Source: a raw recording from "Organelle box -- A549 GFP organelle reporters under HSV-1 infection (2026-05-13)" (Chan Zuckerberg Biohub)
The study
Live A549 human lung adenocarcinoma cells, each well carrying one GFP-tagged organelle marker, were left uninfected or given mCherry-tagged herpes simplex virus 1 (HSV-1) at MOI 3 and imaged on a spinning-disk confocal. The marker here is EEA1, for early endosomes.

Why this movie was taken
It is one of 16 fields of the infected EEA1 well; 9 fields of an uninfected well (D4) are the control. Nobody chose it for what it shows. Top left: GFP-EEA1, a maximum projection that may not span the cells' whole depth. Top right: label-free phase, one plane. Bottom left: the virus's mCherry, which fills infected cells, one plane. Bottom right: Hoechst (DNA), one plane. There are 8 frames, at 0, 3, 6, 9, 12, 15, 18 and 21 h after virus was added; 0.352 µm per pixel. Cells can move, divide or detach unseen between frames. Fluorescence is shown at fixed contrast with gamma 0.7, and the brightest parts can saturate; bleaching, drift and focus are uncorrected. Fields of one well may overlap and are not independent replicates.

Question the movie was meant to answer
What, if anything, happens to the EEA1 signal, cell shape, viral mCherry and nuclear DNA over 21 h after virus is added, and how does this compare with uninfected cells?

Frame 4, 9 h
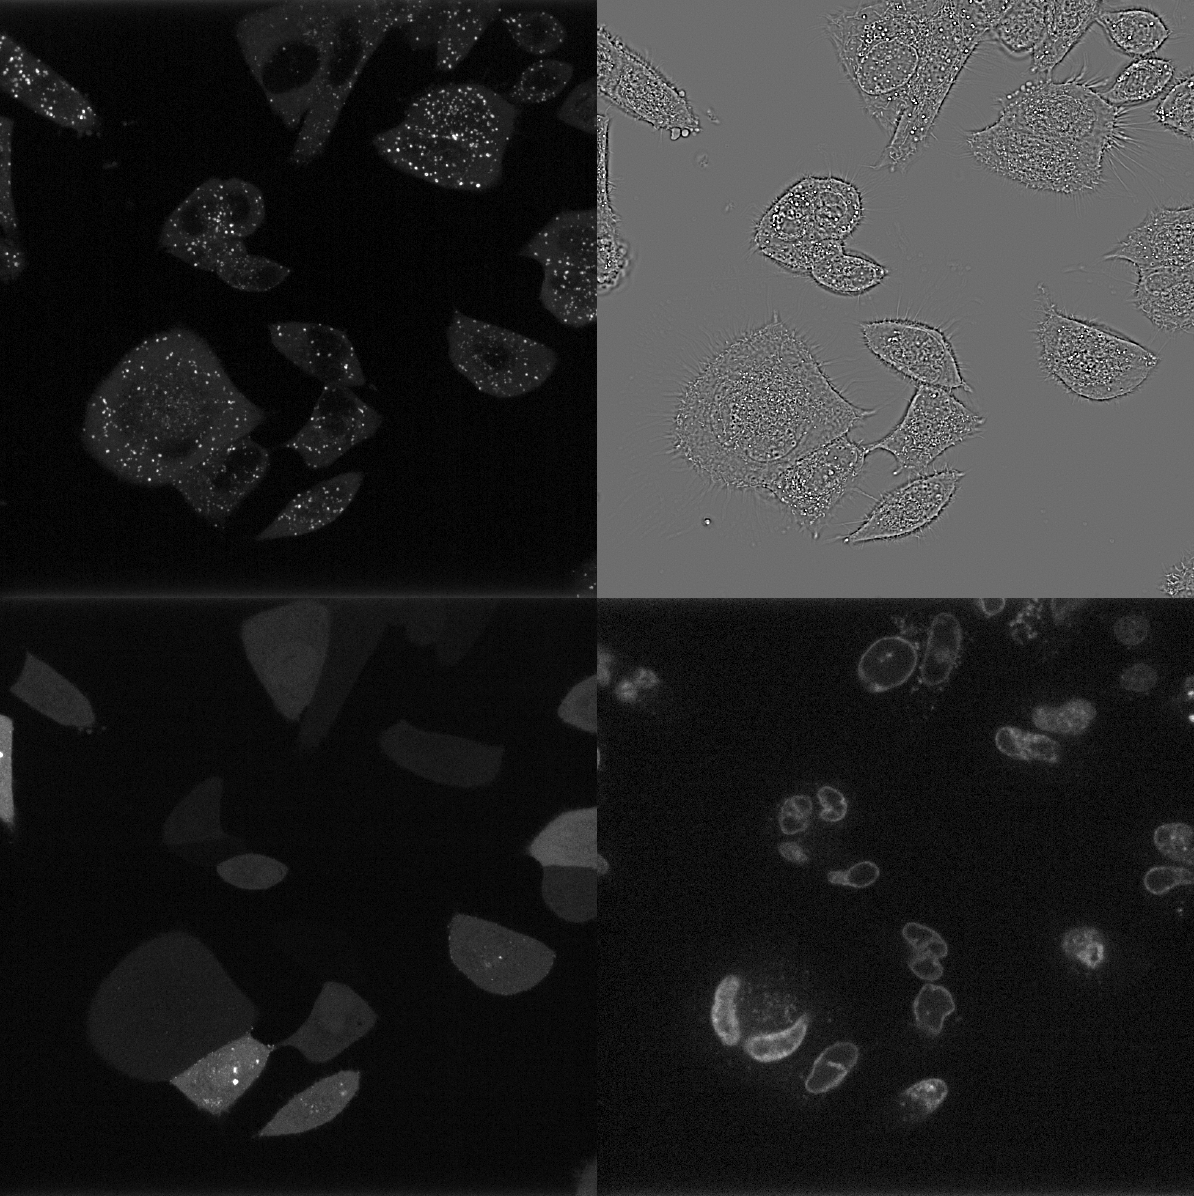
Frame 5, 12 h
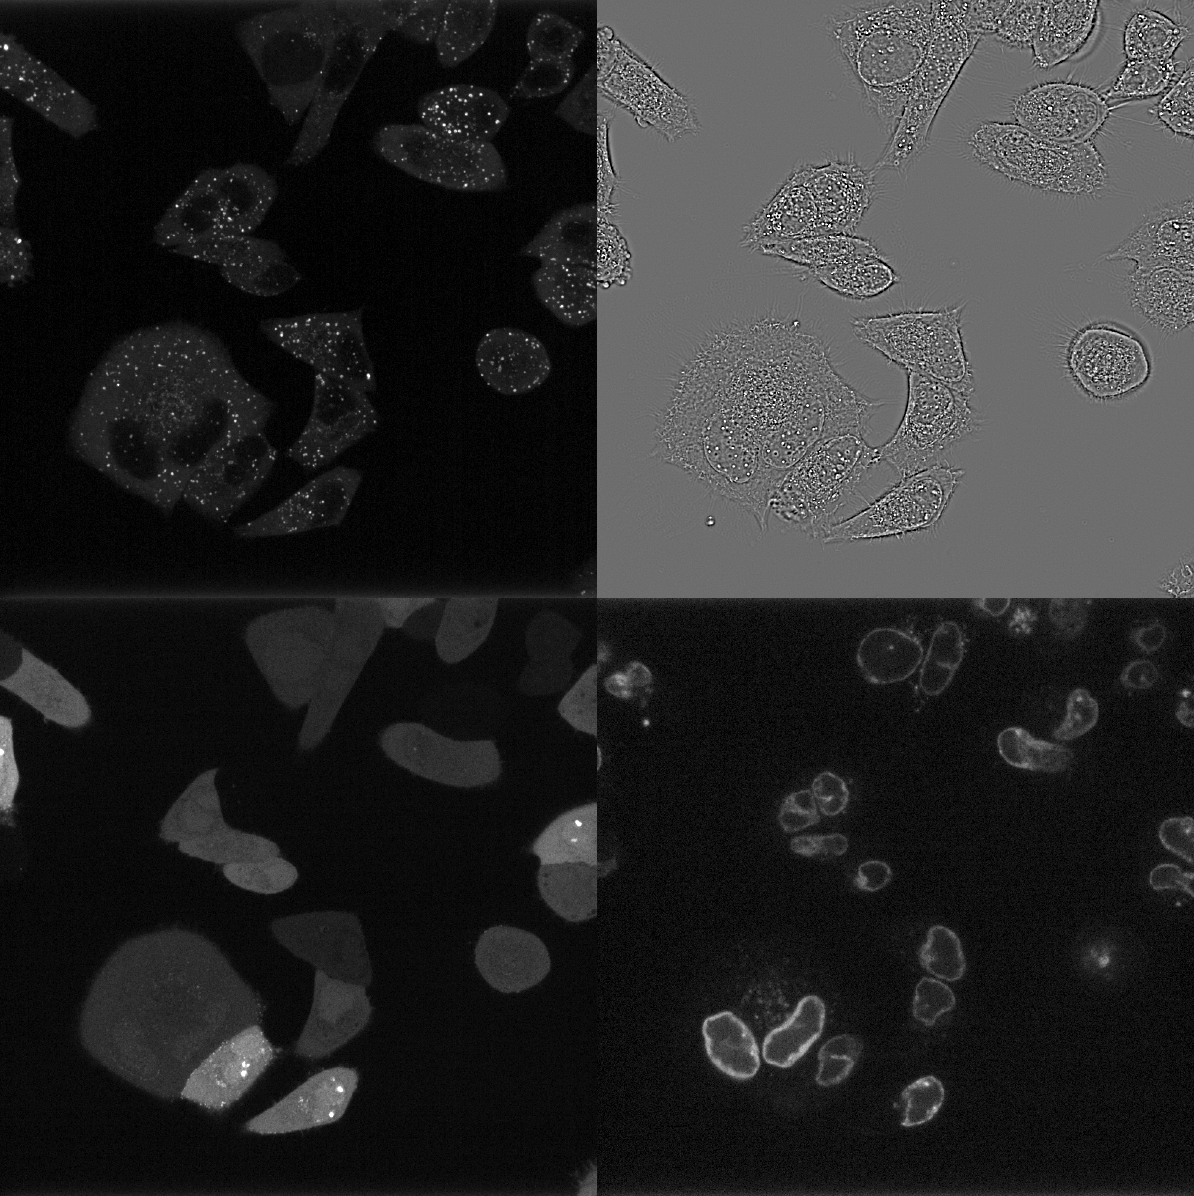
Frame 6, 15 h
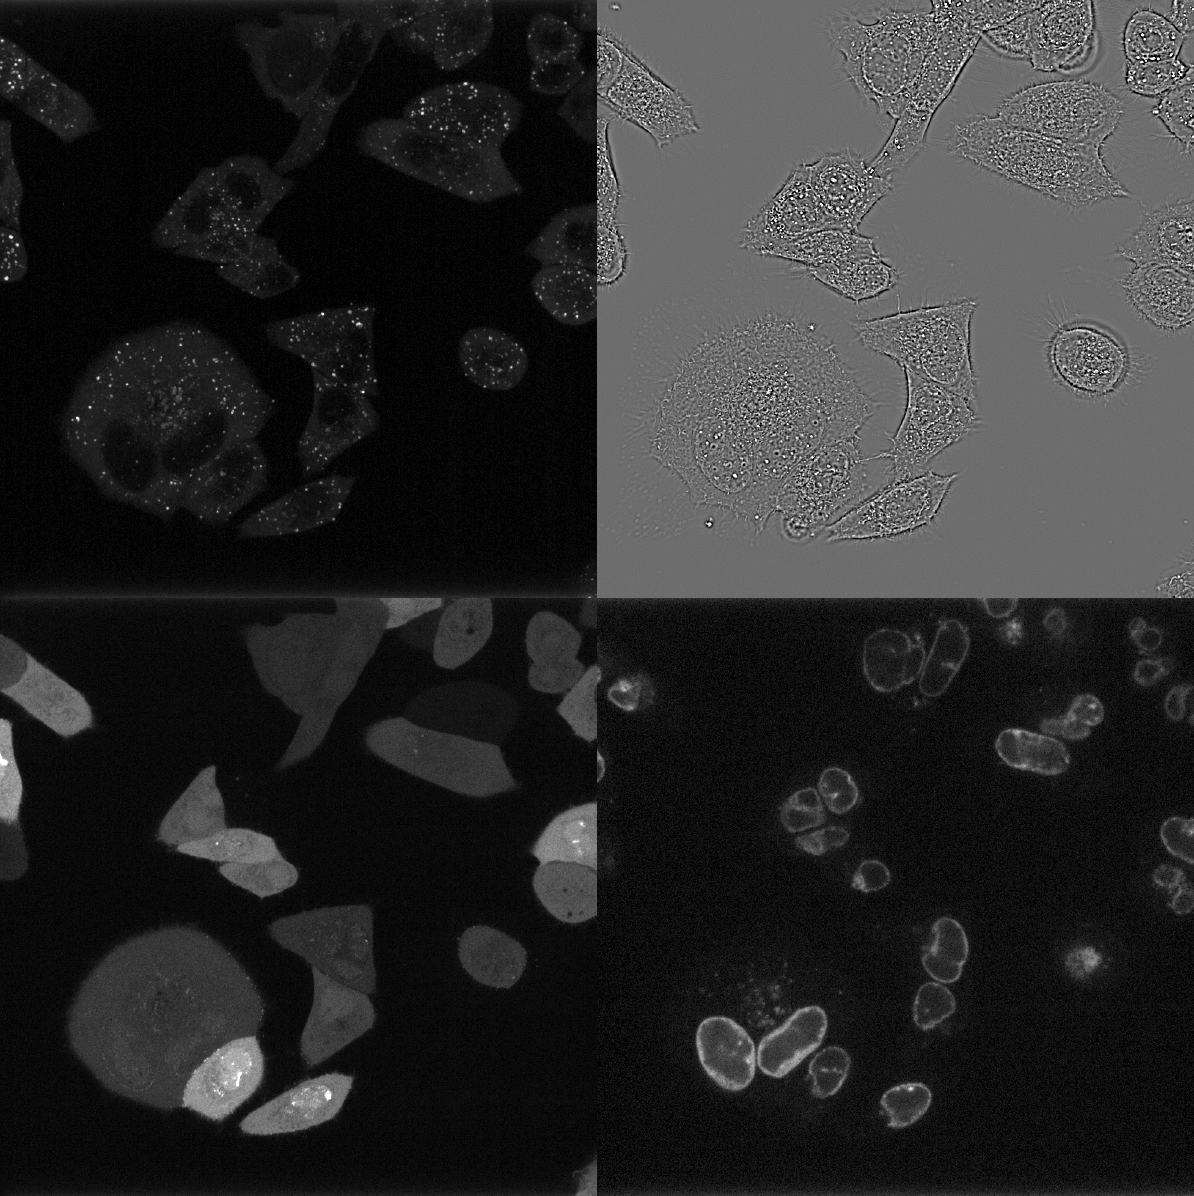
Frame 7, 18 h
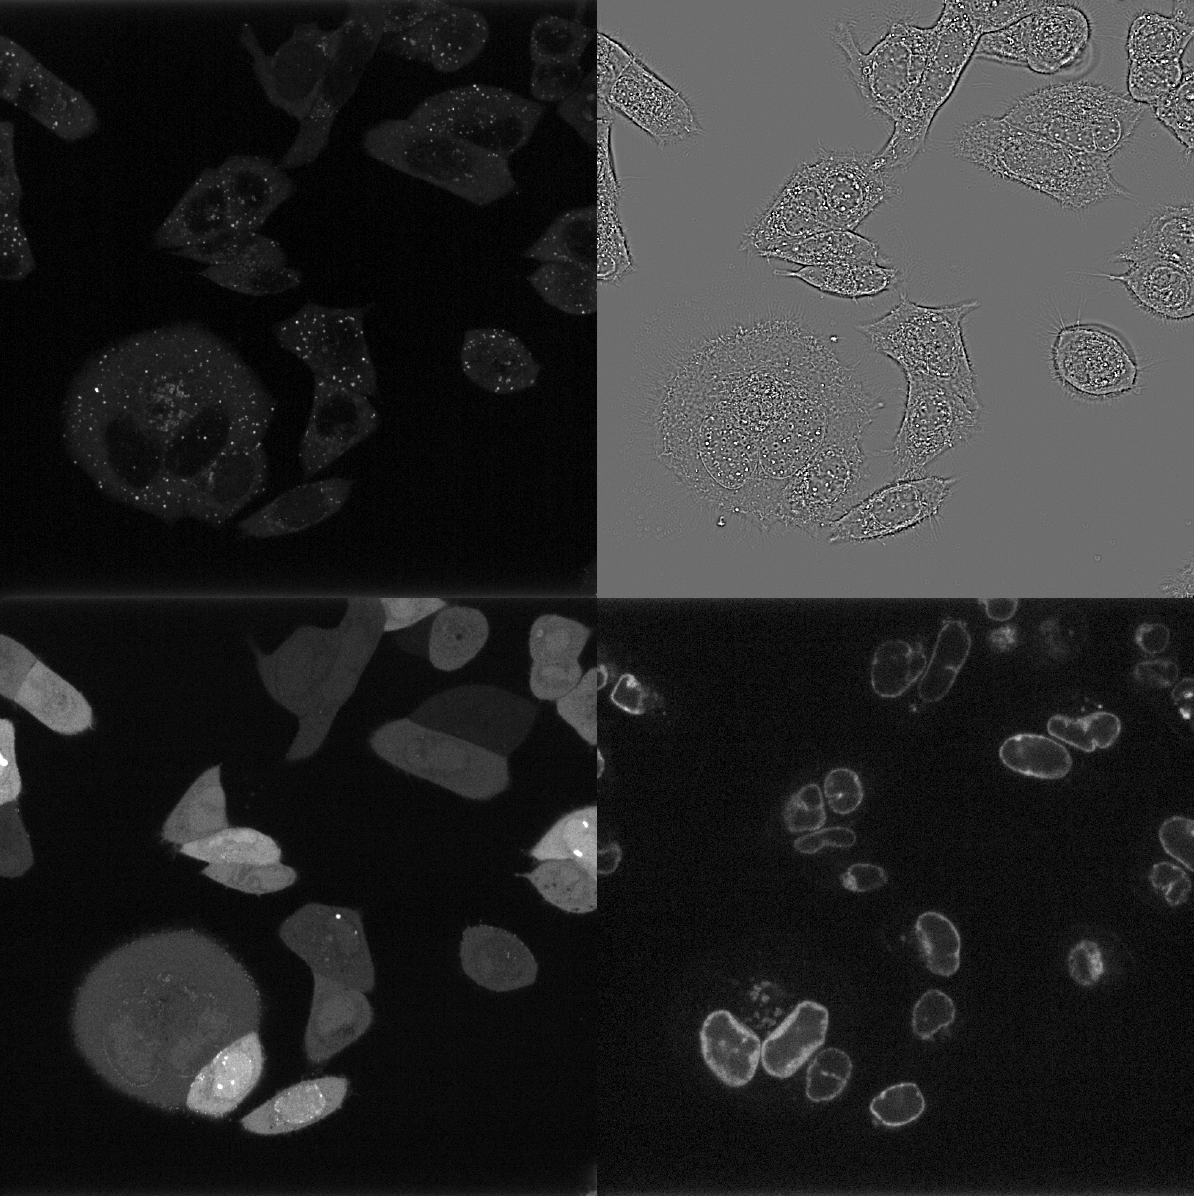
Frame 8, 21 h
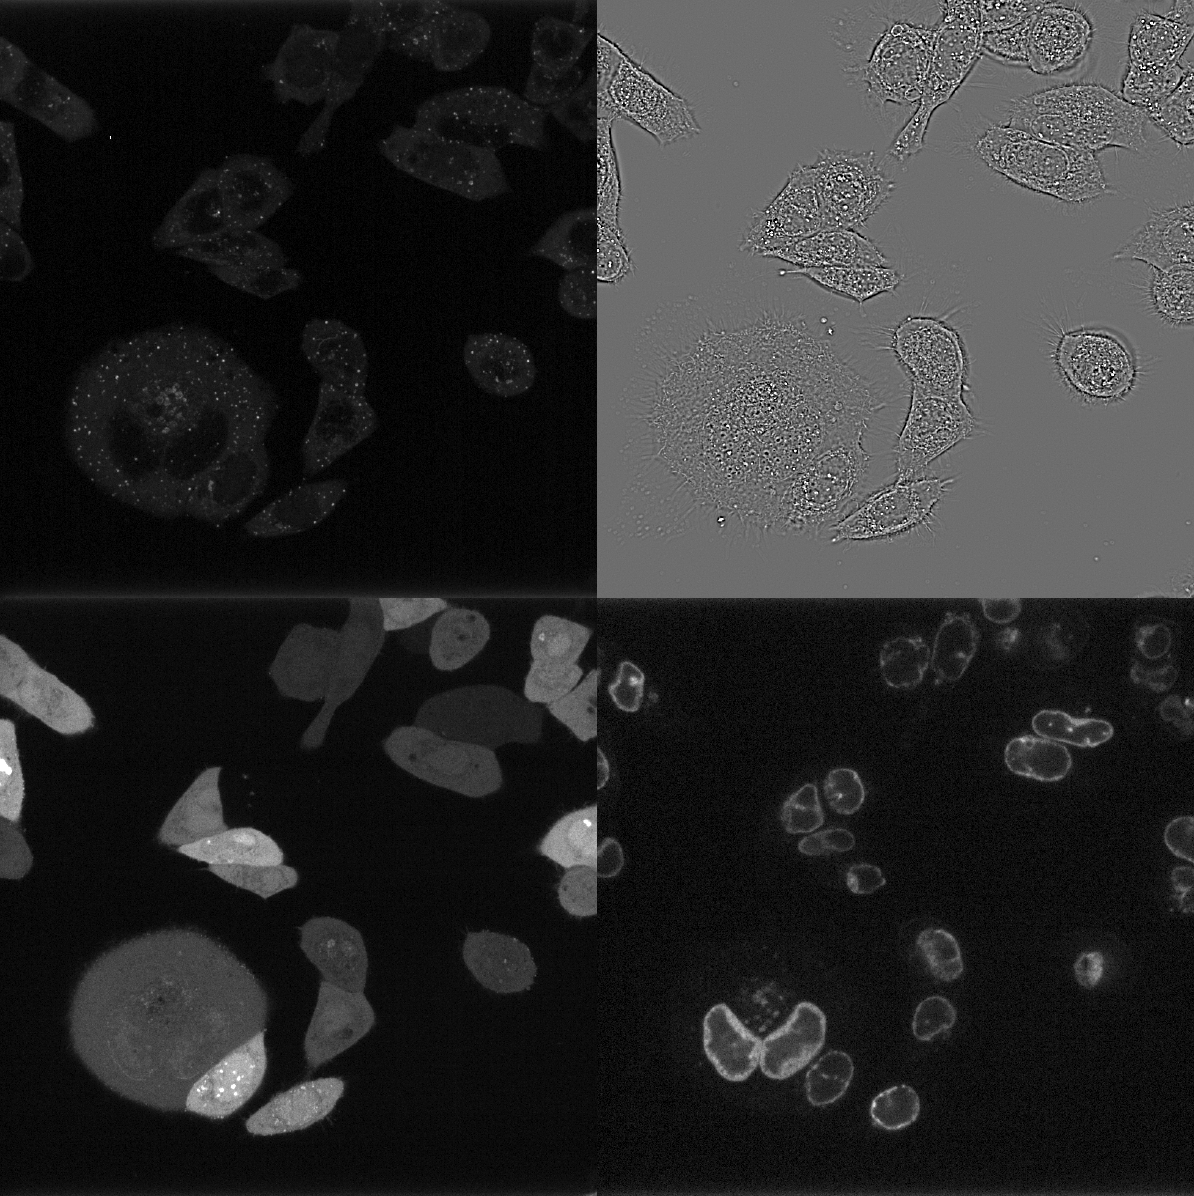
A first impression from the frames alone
Two nuclei sharing one cytoplasm empty in step, then bend around a granular zone where EEA1 collects. Seen: both nuclei are chromatin-filled crescents at 9 h, both are swollen and rimmed by 12 h, and both indent toward the same zone by 18-21 h. EEA1 becomes brighter and coarser there while mCherry outlines the nuclei and speckles the zone. Established: HSV-1 can gather endosomal membranes at a juxtanuclear assembly site in other cells. Inference: a shared pool of viral proteins may synchronise the nuclei, and a crowded centrosomal or assembly compartment may deform nuclei whose lamina is weakened. Folding at 6 h shows that cell geometry also contributes, and the granular Hoechst signal suggests lysosomes may be included.

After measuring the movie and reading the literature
One giant cell: endosome marker overlaps dye-stained granules
In one giant herpes-infected cell with two nuclei, the early-endosome marker between the nuclei coarsens late and comes to overlap DNA-dye-stained granules, but the zone and the nuclear bending came earlier, the overlap was not reproduced by measurement elsewhere, and no special synchrony of the two nuclei was found.

First, what failed or could not be done. The overlap of EEA1 with dye-stained granules was not reproduced: 0 of 3 measurable sites in another infected field, and 7 of 121 infected patches outside the giant cell against 6 of 222 uninfected ones at 12-21 h. No lysosome, Golgi or glycoprotein marker, GFP-free infected cell or drug is available, so identity, autofluorescence and cause are untested. The strongest claims rest on 1 cell.

In that cell two chromatin-filled crescents at 9 h become two swollen, rimmed nuclei at 12 h. This is ordinary HSV-1 replication-compartment growth (abstracts), visible in 3 of 3 other infected fields and 0 of 2 uninfected.

Synchrony is not shown. The two nuclei differ at 6 h. Over four infected fields, 52 same-cytoplasm-like pairs and 118 differing-mCherry pairs do not differ clearly at 9-15 h (p=0.13; nominal p=0.04 at 15 h alone), and 3 h sampling is coarse.

EEA1 does not measurably accumulate. Zone GFP falls from 19.1 to 16.2 between 9 and 21 h while its surroundings fall from 20.6 to 11.2. Its form changes: coarse, partly ring-shaped vesicles appear, though the coarseness measure depends on region placement and was high at 6 h too. Overlap with Hoechst granules rises from 0.13-0.14 at 9 h to 0.62-0.65 at 21 h. Part of that rise is optical: with the brightest puncta clipped, 0.36 is already present at 9 h, reaching 0.67-0.70 late. All 7 giant-cell patches at 12-21 h exceed 0.35, against 7 of 422 uninfected patches over 0-21 h.

Could the raw-data handling create it? GFP is a maximum projection and Hoechst a single plane, so true co-position in depth is unknown, and movement between exposures lowers early values. Ring shapes are less easily explained this way but were judged by eye. Dye leak is unlikely because bright nuclei are dark in GFP; autofluorescence remains open.

Bending does not follow coarsening: concavity was greatest at 9 h and relaxed by 12-15 h; later values vary with threshold. Cell rounding and respreading explain it at least as well.

Nearest print, opened: PMC7948757, where EEA1, Rab4a and lysosomes gather beside the nucleus in HSV-1-infected fibroblasts and late nuclei are often indented. What is left as new is a persistent EEA1-granule overlap in one epithelial cell. The record has no paper. This is a modest lead, best settled with LAMP1 labelling and a GFP-free infected well.

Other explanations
1. Autofluorescence (for example lipofuscin in an old giant cell) or dye leak makes the zone's GFP. For: confined to one unusual cell; some overlap is already present at 9 h once bright puncta are clipped; no GFP-free cell. Against: far brighter Hoechst nuclei are dark in GFP, which argues against leak; granules in uninfected cells reach r>0.35 in only 7 of 422 patches over 0-21 h; Hoechst excess is steady (23.8-28.2) while overlap rises. About 20%, mostly autofluorescence.
2. Imaging: GFP is a z-projection, Hoechst one plane taken at another moment; slower vesicles and dimmer puncta late would raise the correlation. Supported in part by clipping. It does not make ring shapes, though these are by eye. About 15% as the main cause.
3. The zone bends the nuclei. For: indentation faces it; clefts hold EEA1 clumps in C_4_7. Against: bending was strongest before coarsening; cells round and respread between 3 and 9 h. About 10%.
4. Shared viral proteins synchronise nuclei. Median difference in log rim/centre, same-cytoplasm-like vs different-mCherry neighbours: 9 h 0.235 (n=21) vs 0.206 (n=35), p=0.95; 12 h 0.131 (12) vs 0.158 (31), p=0.41; 15 h 0.114 (19) vs 0.248 (52), p=0.04; 21 h 0.180 (8) vs 0.154 (42), p=0.91; pooled 9-15 h 52 vs 118 pairs, p=0.13. Pairs classed by mCherry, not verified borders; 3 h sampling is coarse. About 20%, not shown.

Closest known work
PMC7948757 (opened), nearest: HSV-1 in HFF fibroblasts; early endosomes (Rab4a live, EEA1 fixed) and lysosomes (SiR-lysosome) gather at the juxtanuclear assembly compartment, then disperse; late cells 'often contain nuclei with indentations'. Figures not seen, text only. Same: juxtanuclear EEA1 and lysosomes, late indentation. Left as new: overlap of coarse EEA1-GFP with Hoechst-stained granules, persisting to 21 h, in one A549 cell.
PMC11265375 (opened in passages): single centrosomal HSV-1 assembly compartment in neuronal cells; dispersed sites in epithelial cells. Our zone is not shown to be an assembly site.
PMC3447744 (abstract only): cytomegalovirus kidney-shaped nucleus around its assembly compartment; similar geometry, other virus.
PMC6832731, PMC5473834, PMC5378911 (abstracts only): HSV-1 replication-compartment growth and chromatin pushed to the rim; cover the nuclear 'emptying'.
Synchrony in multinucleate HSV-1 cells: nothing found in one search.

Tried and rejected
Unseeded segmentation merged the nuclei. Whole-perinuclear GFP-Hoechst correlation was near zero in the main field and erratic in C_4_7, including 0.28 at 0 h and 0.70 at 21 h; nuclear masking there used a fixed threshold, so neither sign is used. Sparse-granule enrichment, a broken patch detector and an invalid cleft ratio were discarded. Corrected radial profile, used as a negative: near/far puncta at 21 h 1.28, 2.02, 0.96, 1.65 in infected fields against 1.45-1.70 in the same fields at 0 h and 1.07-1.18 in controls at 21 h; infected puncta dimmed about 5-13 fold, controls 1.1-1.5 fold. Unclipped patch test: infected 18-21 h vs uninfected 12-21 h p=0.24 in medians. Correction: my earlier '0 of 422' uninfected patches was rounding; unclipped it is 1 of 422 (r 0.39), clipped 7 of 422. The patch test finds the giant cell, so it can detect a case; narrow clefts are masked.

